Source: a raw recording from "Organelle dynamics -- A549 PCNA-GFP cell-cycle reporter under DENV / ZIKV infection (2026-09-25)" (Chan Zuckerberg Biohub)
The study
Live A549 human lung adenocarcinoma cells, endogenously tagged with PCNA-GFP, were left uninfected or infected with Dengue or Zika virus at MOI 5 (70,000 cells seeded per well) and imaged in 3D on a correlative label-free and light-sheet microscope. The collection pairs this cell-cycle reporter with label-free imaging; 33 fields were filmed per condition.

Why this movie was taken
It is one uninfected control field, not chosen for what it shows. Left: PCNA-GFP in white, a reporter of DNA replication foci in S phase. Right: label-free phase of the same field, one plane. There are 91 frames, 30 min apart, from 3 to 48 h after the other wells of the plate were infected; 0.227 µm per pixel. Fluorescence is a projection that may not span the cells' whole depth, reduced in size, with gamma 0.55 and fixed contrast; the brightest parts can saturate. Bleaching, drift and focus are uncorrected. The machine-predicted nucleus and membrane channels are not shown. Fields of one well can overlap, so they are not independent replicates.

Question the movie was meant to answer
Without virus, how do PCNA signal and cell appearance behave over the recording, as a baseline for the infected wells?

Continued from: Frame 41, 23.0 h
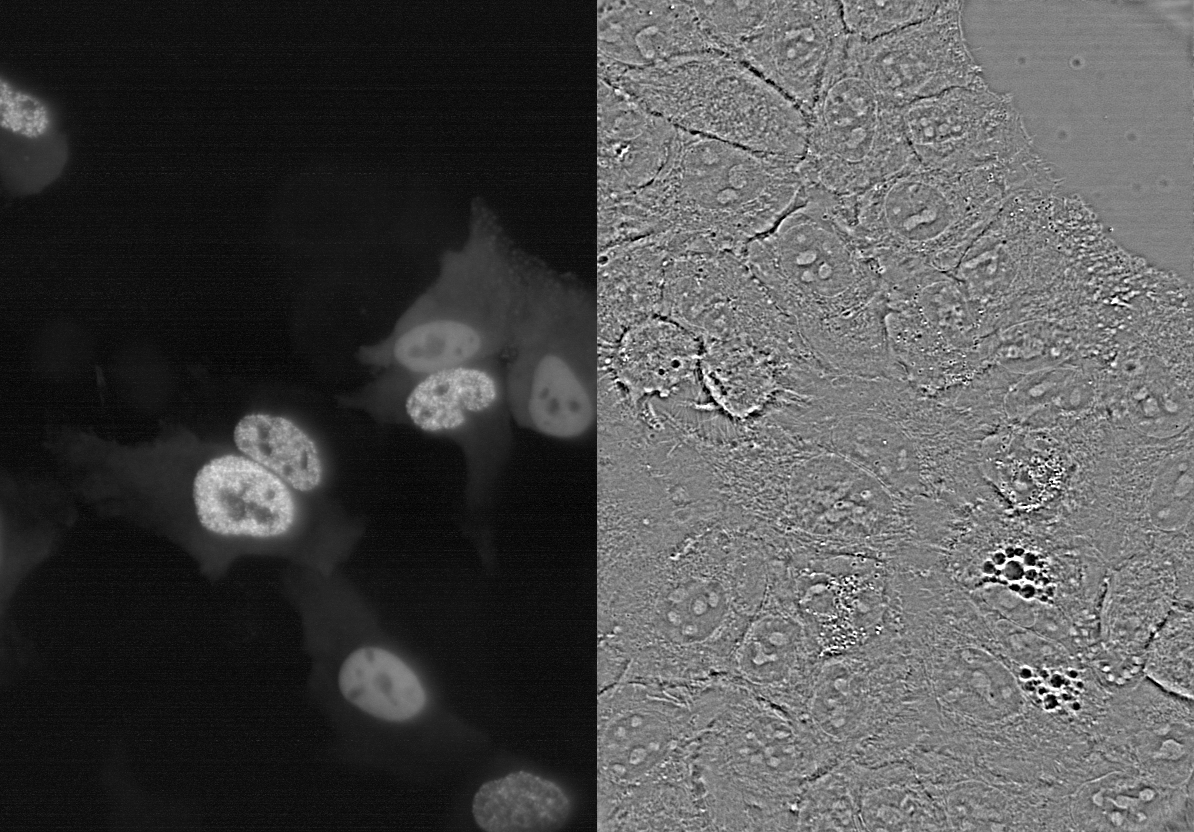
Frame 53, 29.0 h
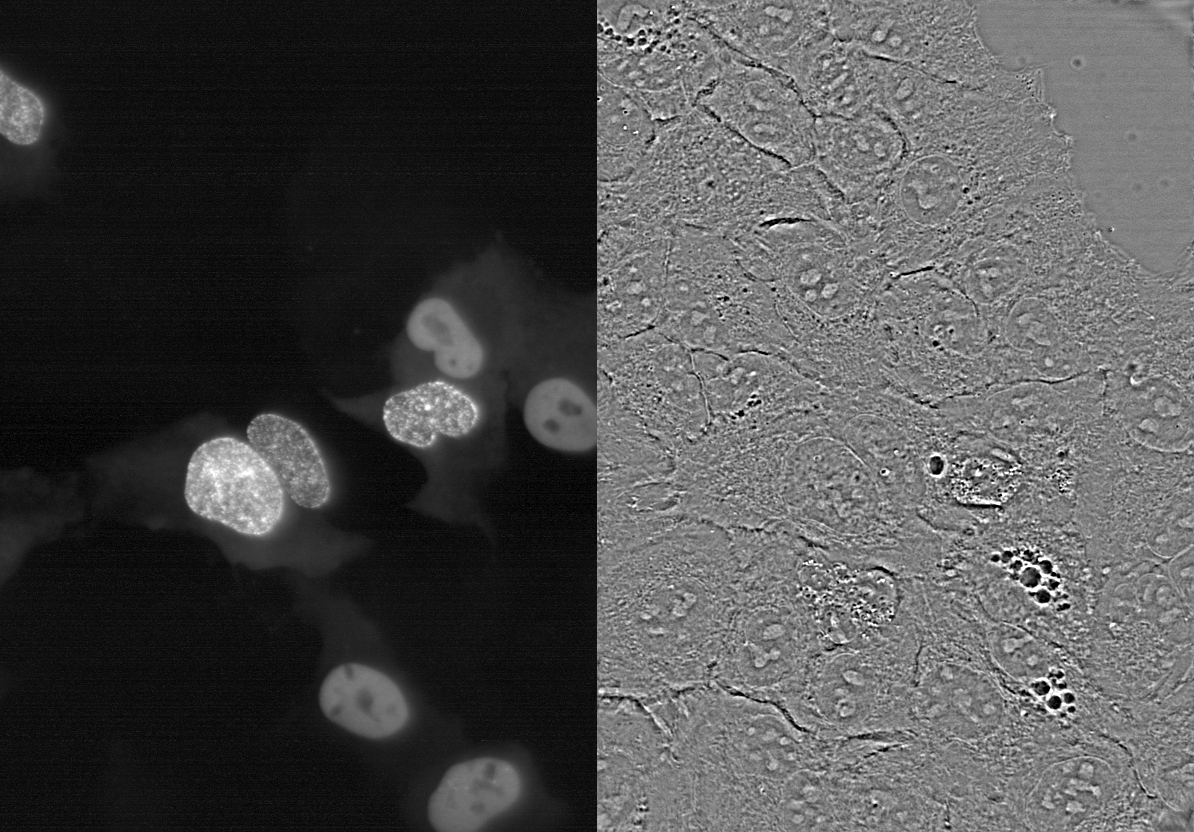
The lower division's faster sister finishes replication. Its PCNA coarsens into separate clusters by 28 h, then within an hour is smooth around dark nucleoli, as expected when the last clamps unload and G2 begins. Its S phase lasted about 13 h. Its sister, born at the same division, still shows no foci after about 19 h. Its nuclear PCNA has not fallen, whereas tagged PCNA declines when RPE-1 cells leave the cycle (PMC5464964), so a very long G1 seems likelier than quiescence; HeLa cells kept their PCNA at confluence in that study, so the test is weak in a cancer line.

The upper division's sisters, together at S-phase entry, now differ. One gathers PCNA into discrete bright foci, while the other has finer, dimmer PCNA with a marked nuclear rim. In the large neighbouring nucleus, foci spread over the nucleolar areas as it enlarges. Both changes probably reflect a shift toward mid-S replication of chromatin at the nuclear edge and around nucleoli.

The right-hand daughters stay smooth, fitting G1. An unlabelled cell near the free edge rounds with a visible metaphase plate at 25 h, is flat by 25.5 h, and by 26 h two cells with new nuclei lie there, so it divided within an hour.

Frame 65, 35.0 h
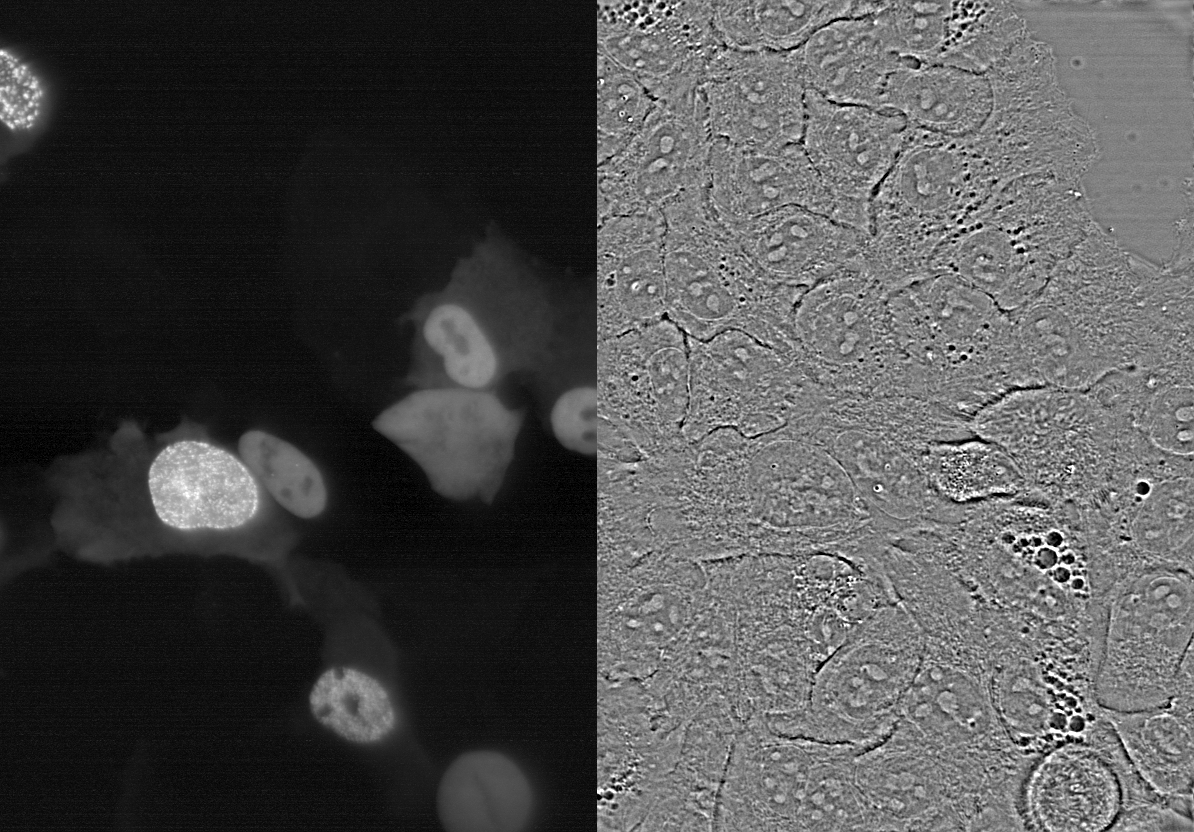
The upper division's sisters finish replicating about two hours apart, and one is already entering mitosis. Its PCNA gathers into large clusters by 32 h, is smooth by 33 h, and fills the whole cell by 35 h without a nuclear outline, as the envelope breaks down. That gives roughly 14 h of S phase and a 2 h G2, short like its mother's. The other sister keeps a few late foci at 34 h and is smooth by 35 h, probably now in G2.

The lower division's slow sister was not permanently arrested: foci fill its nucleus between 32 and 33 h, ending a G1 of about 23 h. Its faster sister, after about 6 h of G2, is rounded at 35 h with a thin dark line through cell-wide PCNA, probably a metaphase plate seen edge-on. G1 and G2 thus both vary widely here without virus.

The upper-left cell reaches late-S clusters. The large nucleus still holds foci after about 14.5 h, and the right-hand daughters stay smooth.

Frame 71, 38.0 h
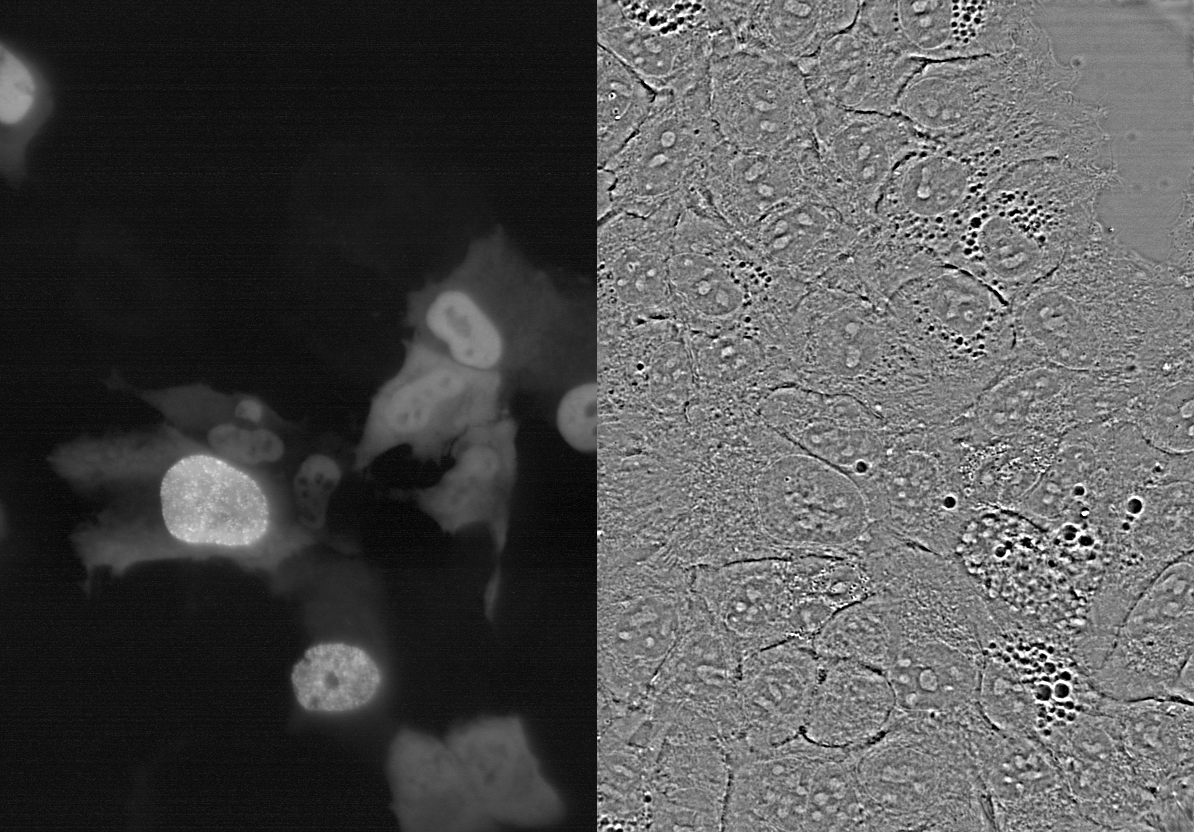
Three labelled cells divide, and G2 proves very short in one. The upper division's first sister rounds with a metaphase plate at 35.5 h and is two blebbing daughters by 36 h. The second, still nuclear and smooth at 35.5 h, shows a plate at 36 h and has cleaved by 36.5 h. Its G2 lasted no more than about 2 h, so a two-hour gap at the end of replication shrank to half an hour at mitosis. One of its daughters has a lobed nucleus with a separate PCNA-containing body about 5 µm across beside it, perhaps a large micronucleus from missegregated chromosomes. The lower division's faster sister cleaves by 35.5 h and its daughters spread.

The upper-left cell loses its late-S clusters by 36 h, about 14.5 h after they first formed, fitting G2. The slow sister and large nucleus keep their foci, though the latter's dim, suggesting replication is winding down.

One daughter of the vacuolated cell's division at 14 h rounds at 37 h and by 37.5 h is two bubbling lobes, each with vacuoles. It is probably dividing again, about 23.5 h after its birth, so a heavily vacuolated cell can keep a normal pace.

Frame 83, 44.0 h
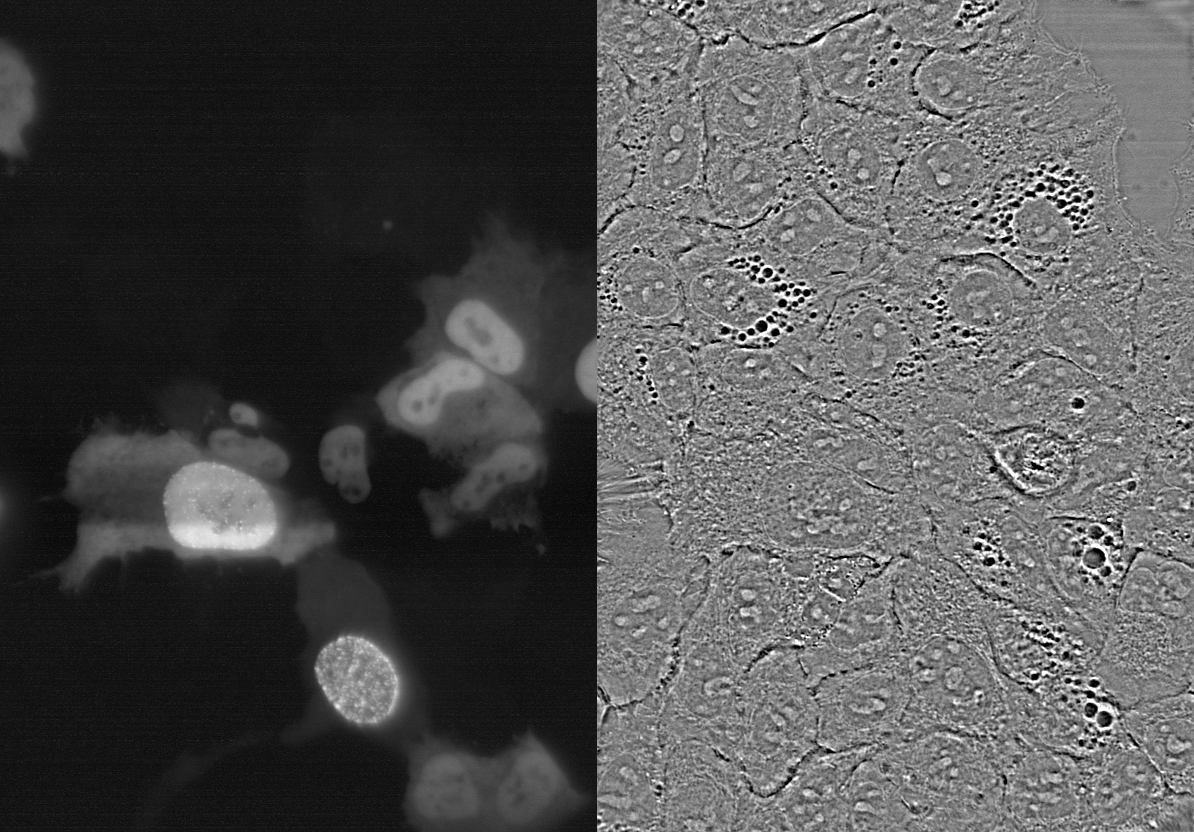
The upper-left cell enters its second mitosis in view: PCNA is nuclear at 38 h and fills a rounded cell at 38.5 h, about 24 h after the far-left cell divided, although its cleavage lies beyond the edge. In the lower division's slow sister, PCNA foci sharpen, gather along the nuclear rim and fill in the dark nucleolar area by 43 to 44 h, probably the mid-S shift to peripheral and perinucleolar chromatin about 11 h after entry. The large nucleus keeps scattered foci nearly 24 h after they appeared, against 13 to 15 h in other cells, and has reached about 420 µm². This fits slow replication of more than the usual DNA; the bright band across it also crosses cytoplasm and is probably optical.

The upper division's granddaughters stay focus-free about 8 h after birth and gain nuclear contrast, fitting G1 import. The probable micronucleus persists. The right-hand daughters still show no foci after about 24 h.

The bubbling vacuolated cell flattens by 40 h into two vacuole clusters, confirming division. The other vacuolated sister is a ball at 42.5 h, cleaves into two bubbling lobes at 43 h and is flat by 44 h, so it too divides, about 29 h after birth. An unlabelled cell is in anaphase at 40.5 h. A small granular cell has contracted by 44 h; mitosis or death is unresolved.

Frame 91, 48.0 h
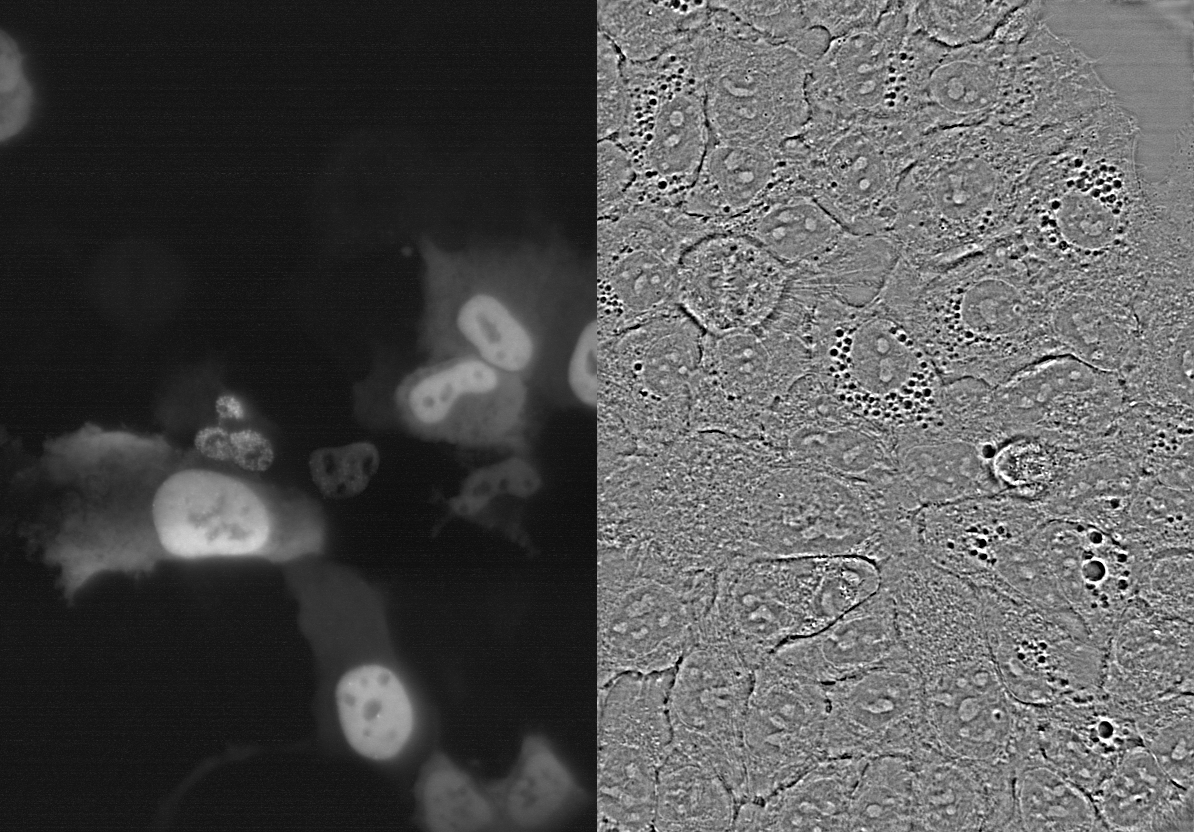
Replication ends in two cells and begins in two newborns. The slow sister's PCNA foci coarsen through mid-S into a few large clusters by 47.5 h, then the nucleus is smooth around dark nucleoli by 48 h, as last clamps unload: an S phase of about 15 h. The large nucleus's scattered foci fade gradually and are gone by 48 h, so its S phase took about 27 h; re-replication on a doubled genome, slow forks or both could explain this.

The daughter with the probable micronucleus switches on foci by 45.5 h, about 9 h after birth. Main nucleus and small body light up together, so the body can still import and load PCNA. Its neighbour, probably its sister, turns speckled only by 48 h.

An unlabelled cell at the right edge rounds at 47 h and is two bubbling lobes by 47.5 h, so it divides. A nearly unlabelled cell with perinuclear vacuoles at 47.5 h rounds with a probable metaphase plate at 48 h. The small granular cell stays contracted for over 4 h without cleaving, favouring degeneration. The right-hand daughters remain focus-free after about 28 h. Without virus, then, replication timing varies widely, and vacuolation and rounding alone do not mean death.

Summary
PCNA clamps load onto DNA at replication sites and unload when synthesis ends, so bright nuclear foci mark S phase, while smooth nuclei fit G1 or G2. At mitosis the envelope opens and PCNA fills the cell. These uninfected A549 cells cycled out of step for 45 h as their sheet closed most of its gaps. Two labelled cells left S phase by 6.5 to 8 h and had divided by 10 to 10.5 h. One daughter pair began replicating together at 19 h, finished about 14 to 15.5 h later, and divided at 36 to 36.5 h. The other pair split: one sister entered S near 16 h and divided by 35.5 h, while the other waited until 32 to 33 h and finished at 48 h. A far-left cell probably divided at 14.5 to 15 h, and its daughter was replicating by 21.5 h and entered mitosis at 38.5 h. The right-hand cell divided at 19.5 h, and its daughters stayed focus-free for about 28 h. One large nucleus held foci from 20.5 h to nearly 48 h without dividing. Cells lacking obvious PCNA-GFP also divided, including a vacuolated cell at 14 h whose two daughters divided again at 37.5 and 43 h.

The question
The movie answers partly. PCNA signal has no single baseline level: it alternates between smooth and focal nuclei, and dims and spreads through the cell at mitosis. The 11, 20 and 35 h frames show these states side by side. S phase usually took about 13 to 15 h, visible G2 about 1 to 6 h, G1 from 6 h to over 20 h, and a whole cycle most often 24 to 26 h. In phase, cells spread toward confluence, gained vacuoles, and rounded for about an hour or less to divide. Only a few labelled lineages can be followed, smooth G1 and G2 nuclei are separable mainly by history and size, and no infected field is shown here, so viral effects cannot be judged.

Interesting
1. The large nucleus probably replicated twice without dividing. It lost a first set of PCNA foci at 14 h at about 310 µm², the size of a neighbouring nucleus in G2, regained foci at 20.5 h, and reached about 420 µm², where G1 nuclei are mostly 150 to 220 µm². Confidence is high for the prolonged foci and moderate for endoreplication; a long G1 with slow or stressed S phase remains possible. Test with a Geminin/Cdt1 reporter, an EdU pulse, DNA content and γH2AX.

2. Sisters born together entered S phase about 16 h apart, and the right-hand pair never did. The slow sister kept its nuclear PCNA while waiting, which argues for a long G1 rather than quiescence, though HeLa cells also keep PCNA at confluence (PMC5464964). Inherited damage, differing p21 or crowding could be the cause, which is a guess. Test with p21 and CDK2 reporters at several densities.

3. Perinuclear vacuoles multiply late: dark round bodies in the field rise about fivefold between 11 and 48 h, and another field of this well shows a late rise too. Heavily vacuolated cells still divided. The bodies are dark where nucleoli are bright, which hints at fluid-filled vacuoles rather than dense lipid droplets or lamellar bodies, but one plane can mislead. Test with BODIPY and LAMP1 or ABCA3 staining; any vacuole or lipid readout in infected wells needs this control.

